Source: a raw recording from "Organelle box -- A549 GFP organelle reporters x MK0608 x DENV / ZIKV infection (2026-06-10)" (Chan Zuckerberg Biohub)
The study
Live A549 human lung adenocarcinoma cells carry one GFP organelle marker and one mCherry virus reporter, and are left uninfected or infected with dengue or Zika virus, with MK-0608 (an inhibitor of viral genome replication) or its solvent DMSO.

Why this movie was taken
It is one of 16 fields of the Zika plus DMSO (no drug) well; fields may overlap and are not independent replicates. Comparison wells have Zika plus 30 µM MK-0608, or no virus with either treatment. Top left: GFP-G3BP1, a stress granule marker (maximum projection, perhaps not the whole cell depth). Top right: label-free phase, one plane. Bottom left: mCherry pAL17, a Zika translocation sensor; from general knowledge, not the record, such sensors are anchored in the endoplasmic reticulum and enter the nucleus once cut by viral protease. Bottom right: merge, GFP green, mCherry magenta. Four frames at 0, 6, 12 and 18 h after the first; filming began a few hours after virus was added, dose not given. 0.352 µm per pixel. Gamma 0.7, fixed contrast; bright parts can saturate. No bleaching, drift or focus correction. Cells can move, divide or detach unseen between frames.

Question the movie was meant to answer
Do the distributions of G3BP1 and the Zika sensor, and the cells' shape, change over 18 h, and in which cells?

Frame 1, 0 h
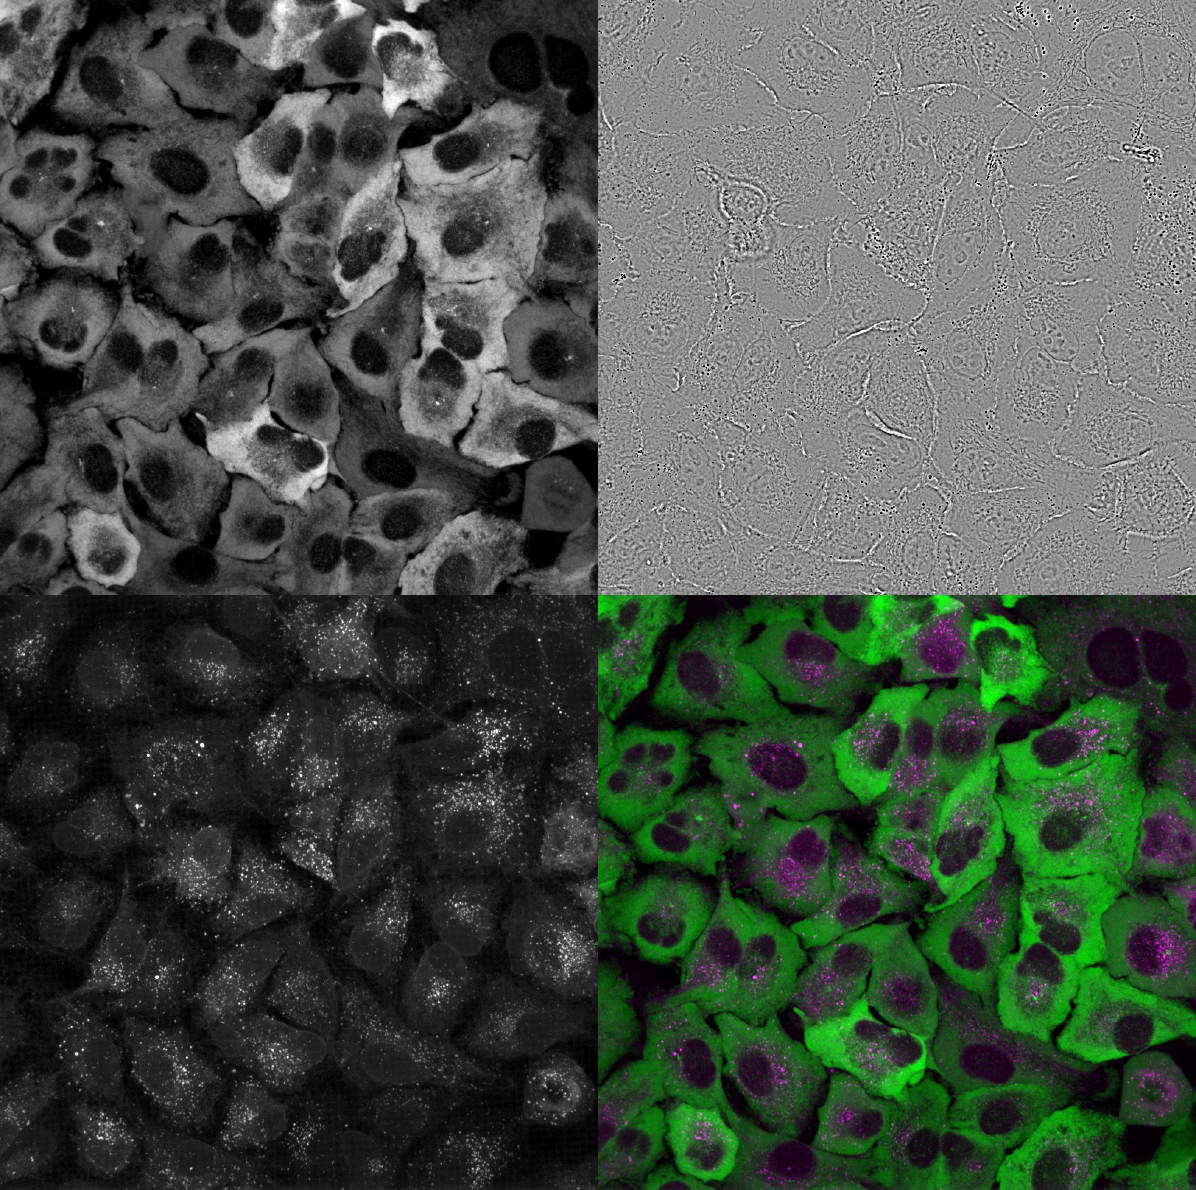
These A549 lung epithelial cells form a nearly confluent sheet in which the early hours of Zika infection are being followed, with no drug to hold back genome replication. G3BP1 is a cytosolic RNA-binding protein; when translation stalls under stress, it normally condenses with untranslated mRNA into stress granules. Flaviviruses replicate on ER membranes, and in other studies they often suppress these granules. The sensor, presumably ER-anchored, should release mCherry into the nucleus once viral protease accumulates, so it reports viral protein production rather than entry.

At this point the cells are indistinguishable from uninfected ones. G3BP1 is spread through the cytoplasm and largely excluded from nuclei, with only a few small foci in some cells; uninfected cells carry similar foci, so these are not a stress granule response. Its level differs greatly between neighbours, probably from uneven reporter expression. The sensor lies in faint cytoplasmic signal and many puncta clustered beside nuclei, perhaps lysosomes holding acid-resistant mCherry; uninfected cells have these too. Diffuse mCherry is about equal in nucleus and cytoplasm (median ratio about 1.1), and no nucleus is strongly filled.

Most cells are flat and touching, and several have two or more nuclear profiles. One cell at the lower right edge is dividing, probably in anaphase: two narrow parallel bands exclude G3BP1 where separating chromosomes would lie, and the sensor surrounds them. Which cells virus has entered cannot yet be told.

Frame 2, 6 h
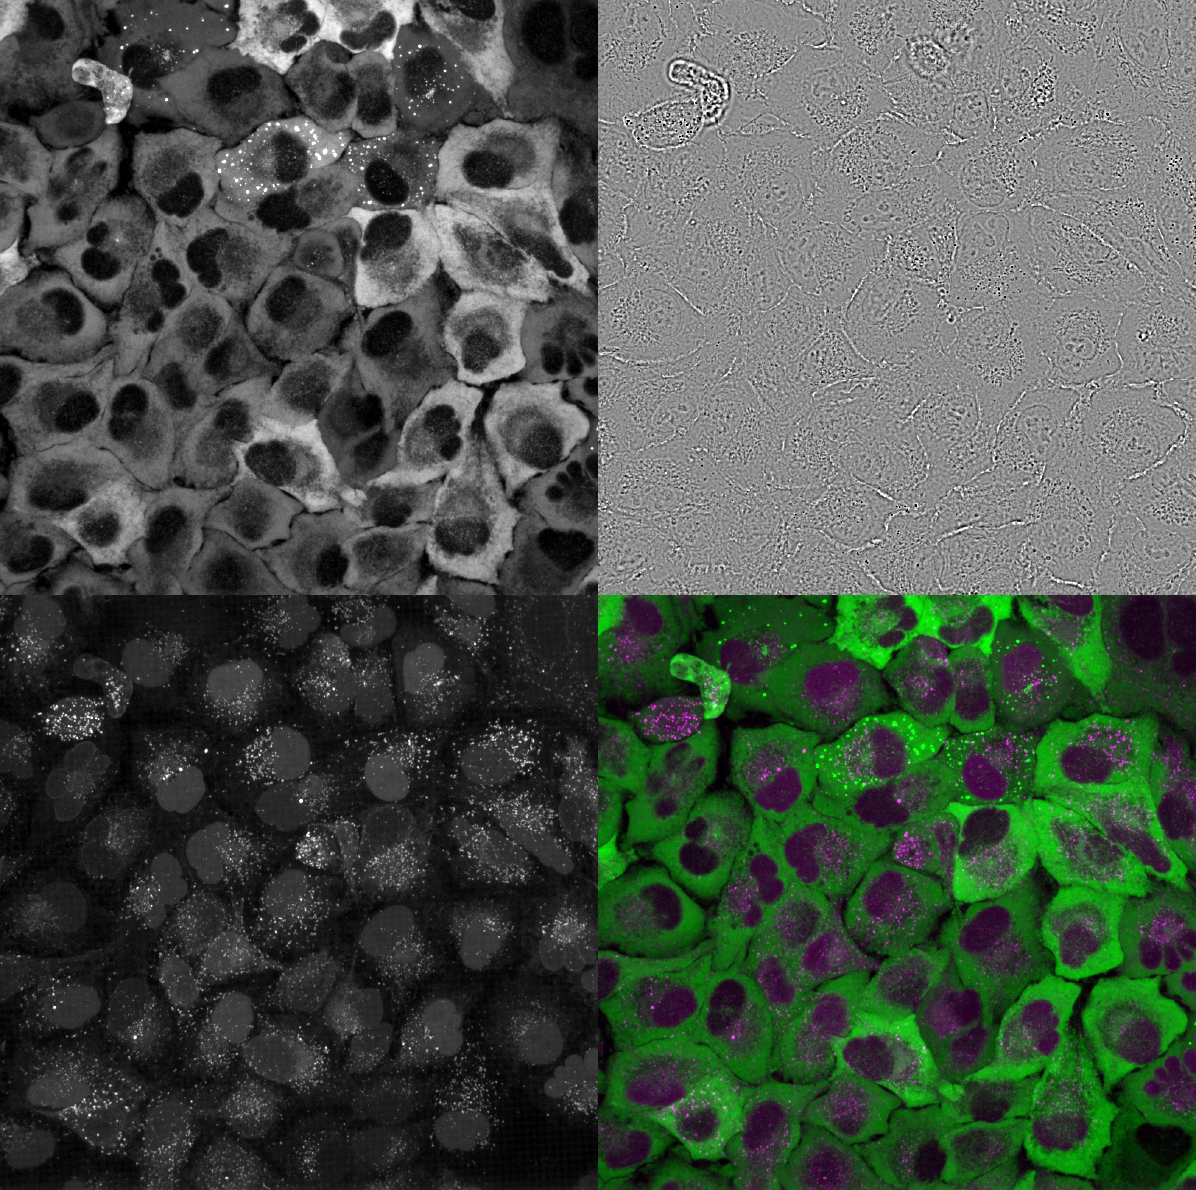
Zika proteins are now probably being made in most of these cells. Diffuse mCherry fills many nuclei that were dark or faint at 0 h, as expected if viral protease has cut the sensor from the ER; the median nucleus-to-cytoplasm ratio has doubled to about 2.3, whereas it stays near 1 in an uninfected field. The signal varies between cells, so infection is probably not synchronous.

Many cells also show a round, grainy zone with less G3BP1 beside the nucleus, which is often indented or pushed aside. This fits the perinuclear compartment of concentrated ER described in Zika-infected HeLa cells [PMC10754076], crowding out cytosol and pressing on the nucleus. Uninfected cells also have G3BP1-poor perinuclear areas and lobed nuclei, usually less sharply outlined, so the zone alone does not prove infection and no ER marker confirms it.

G3BP1 has condensed into many bright cytoplasmic foci in about four cells near the top, probably stress granules formed as translation stalls. The clearest of them have mCherry-filled nuclei, yet most cells with such nuclei keep G3BP1 diffuse. Protease activity is therefore not enough, at this stage, to bring granules with it; viral suppression, a later trigger or brief granules missed between frames could explain this.

Most cells remain spread. Two compact, phase-bright bodies at upper left may be dying cells, but such bodies also lie on uninfected sheets, so they need not be due to virus.

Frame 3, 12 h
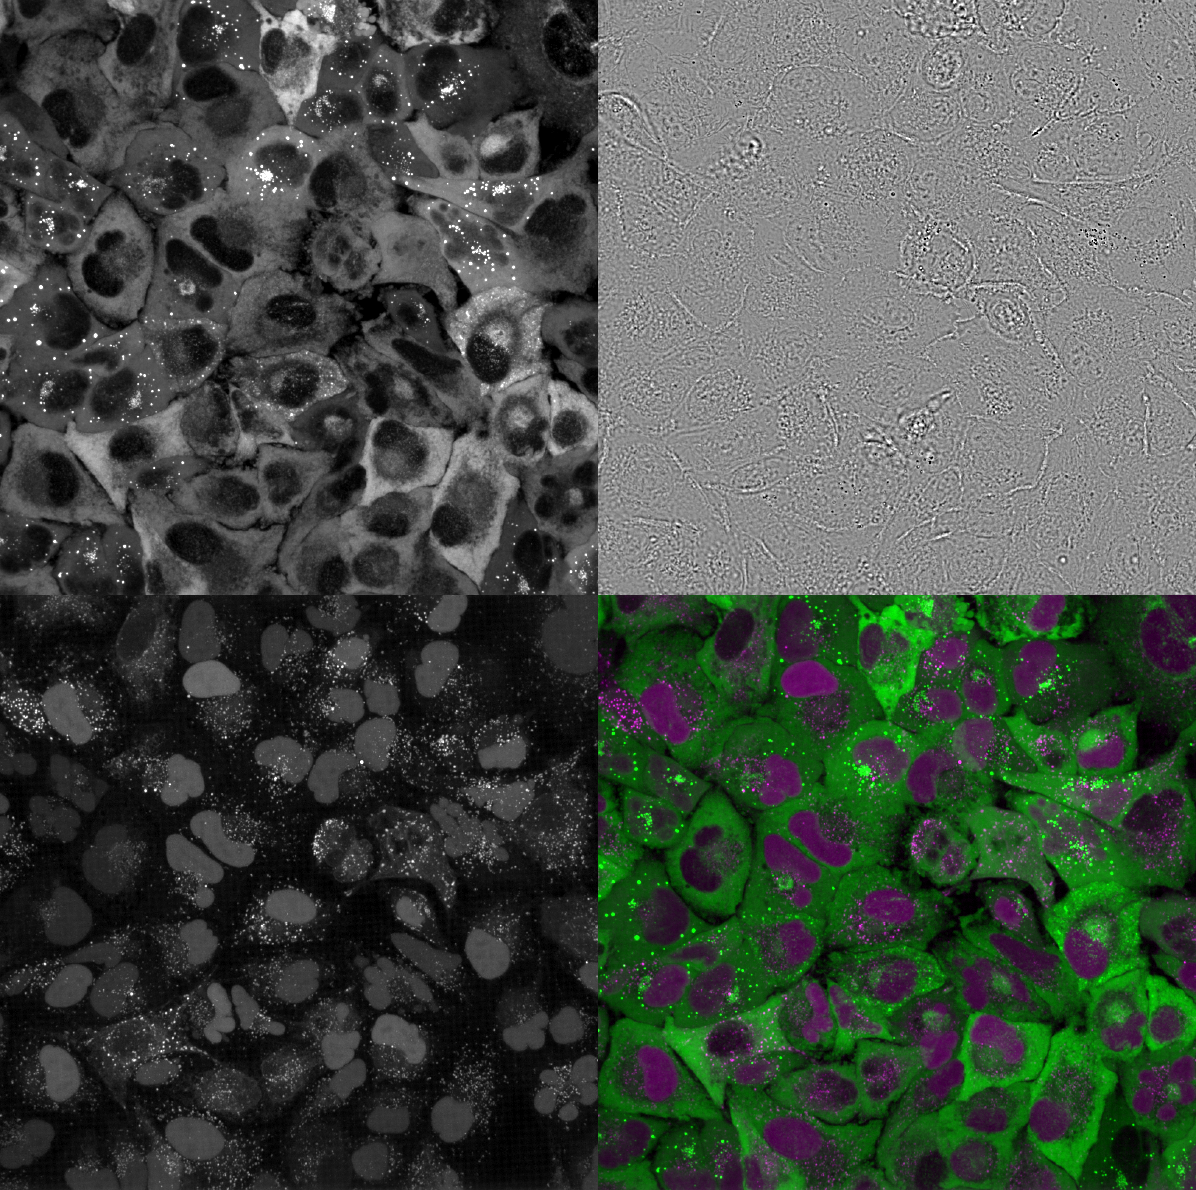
Viral protease activity has continued to convert the sensor, because more nuclei are filled with mCherry and many are brighter than at 6 h. The diffuse mCherry around nuclei has meanwhile fallen by roughly 40%, as expected if the ER-held pool is being used up faster than it is replaced; an uninfected field shows no such loss. Several nuclei remain dim, so the cells are still out of step.

The stress response has spread from about four cells to roughly a third of the sheet, with bright G3BP1 foci now scattered through the cytoplasm or clustered beside the nucleus. One likely trigger is viral double-stranded RNA activating the kinase PKR, on which phosphorylation of eIF2α depends in Zika-infected A549 cells [PMC10653888], although these markers cannot show that. Granule-bearing cells include both dim and bright nuclei, and several strongly filled cells still keep G3BP1 diffuse, so protease level alone does not predict granules.

In several other cells G3BP1 forms a compact patch or ring within the juxtanuclear zone that earlier held little of it, perhaps cytosol trapped among rearranged membranes or protein drawn to viral RNA, with which G3BP1 colocalizes in infected cells elsewhere [PMC6613768]. One strongly expressing cell on the right has both such a patch and fine bright speckles throughout its cytoplasm.

Cells near the centre have rounded or narrowed with ragged edges and gaps between them, suggesting early cytopathic damage, though most remain attached.

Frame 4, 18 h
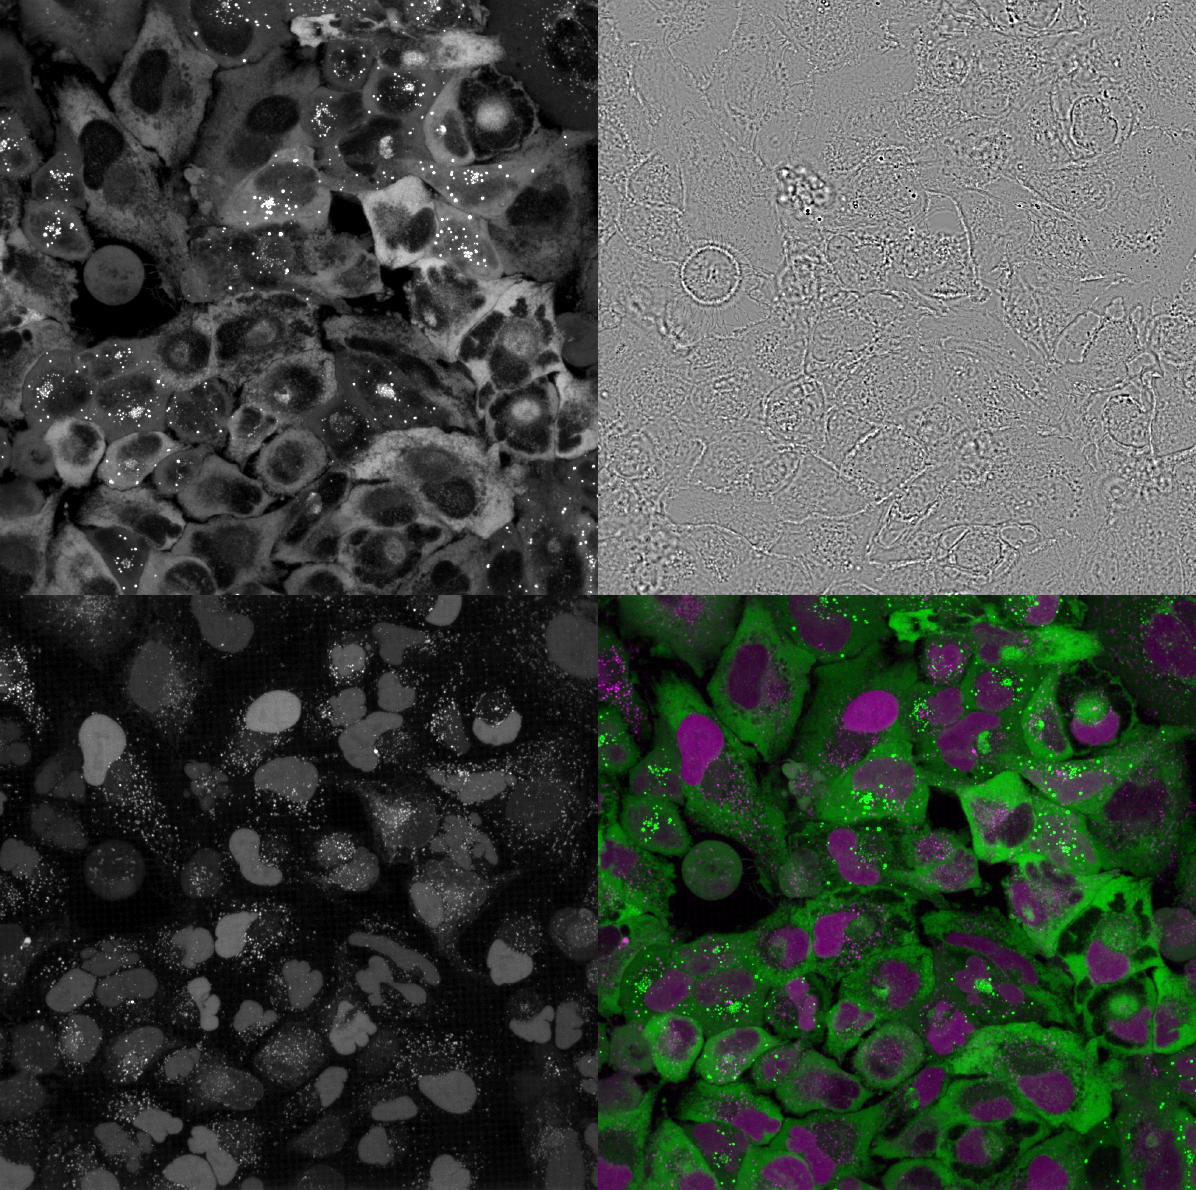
The infection has moved from spreading viral protein production toward structural damage. Most nuclei already held mCherry and gained little more (median about 8% in nuclei that could be matched), but two toward the upper left, already among the brightest at 12 h, have brightened by roughly 35–40%. A probable latecomer near them, whose nucleus was darker than its cytoplasm at 12 h, now has a weakly filled nucleus, as expected if protease has just begun releasing the sensor from the ER.

Stress granules still occupy roughly a third of the cells, without clear further spread. Several recognisable cells carry them at both times, scattered or clustered beside the nucleus, so the response either lasts for hours or recurs in the same cells.

Cells along the right, and one near the lower edge, have developed large lobed G3BP1-free spaces with clear outlines in phase. These are probably vacuoles from swollen ER, a known Zika effect [PMC6971992]. Two of the right-hand cells already had a G3BP1 patch beside the nucleus at 12 h. The one that was also finely speckled has lost its speckles as the vacuoles formed. The other, at upper right, now has a crescent nucleus bent around a rounded G3BP1 core, suggesting that the juxtanuclear compartment is deforming it.

One cell has rounded smoothly beside a gap, tethered by retraction fibres, with both markers spread throughout; this looks more like mitosis than death, though death is not excluded. A second rounded cell lies at the right edge. A blebbed body near the first is probably a dying cell. Most of the sheet remains attached.

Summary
Zika makes its proteins and copies its RNA on ER membranes. Its protease should cut the presumably ER-anchored sensor, sending mCherry into the nucleus, while G3BP1 gathers in stress granules if translation stalls. At 0 h, cells looked like uninfected ones: G3BP1 was diffuse with few foci, and no nucleus was strongly filled with mCherry. By 6 h, many nuclei held mCherry, many cells had a G3BP1-poor zone beside an indented nucleus, and about four cells had bright granules. By 12 h, nuclei were fuller, diffuse mCherry around them had fallen, and roughly a third of the cells carried granules; G3BP1 patches or rings also appeared inside some juxtanuclear zones, and central cells narrowed. By 18 h, granules had not clearly spread further, while cells along the right and one near the lower edge held large G3BP1-free spaces, probably vacuoles. Two cells had rounded, one perhaps in mitosis, and a blebbed body was probably dying, but most of the sheet stayed attached. Viral protein production therefore probably preceded widespread stress and structural damage, with cells out of step.

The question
All three features change. The sensor moves into most nuclei, mainly between 0 and 12 h: the median nucleus-to-cytoplasm ratio rises from about 1.1 to 2.3 and then 5.5. G3BP1 enters granules in a few cells at 6 h and about a third at 12 and 18 h, in both dimly and brightly filled cells; in others it stays diffuse or gathers beside the nucleus. Shape changes affect a minority, with narrowing at 12 h and vacuoles at 18 h. The controls support Zika replication as the cause: in two uninfected fields, one with each treatment, the ratio stays near 1 and neither granules nor large vacuoles appear, while in one Zika field with MK-0608 nuclear filling is later and weaker (about 1.9 at 18 h) and bright granules appear only at 18 h, in a handful of cells. Another field of this well repeats the pattern but is not an independent replicate. Lobed nuclei, small G3BP1 foci and weaker perinuclear G3BP1-poor areas also occur without virus. Six-hour gaps allow only some cells to be followed, so the order of events within most cells is uncertain.

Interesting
1. Granules and large vacuoles mostly occupy different cells at 18 h, but they may be successive stages in some. One strongly expressing cell was finely speckled with G3BP1 at 12 h and vacuolated without speckles at 18 h, and a cell in another field of this well appears to do the same. Other granule cells keep their granules for 6 h without vacuoles, and some vacuolated cells were not seen with granules. Confidence is low to moderate, from two cells; imaging every 10–15 minutes with an ER marker would test it.

2. G3BP1 cores lie within juxtanuclear zones at 12 and 18 h, and in two followed cells the core was there before large vacuoles appeared; one nucleus then bent into a crescent around it. The cores could be G3BP1 recruited to viral RNA, with which it colocalizes in fixed infected cells [PMC6613768], or cytosol enclosed by ER. The pattern is clear, its cause uncertain. Staining for double-stranded RNA and NS3, with free GFP as a control, would separate these.

3. Granules reach about a third of the cells here, whereas infection alone produced granules in 0% of Vero cells [PMC5531678] and 1–25% of Huh7 cells, depending on the marker [PMC6613768]. Expressed GFP-G3BP1 could itself promote condensation, or A549 cells may respond more strongly. Diffuse G3BP1 around granules is about 20% dimmer than typical cytosol at 12 and 18 h but not at 6 h, which may mean depletion or lower expression in those cells. Confidence is low. Staining endogenous granule proteins in cells without the reporter, and measuring translation by puromycin labelling with and without a PKR inhibitor, would help.

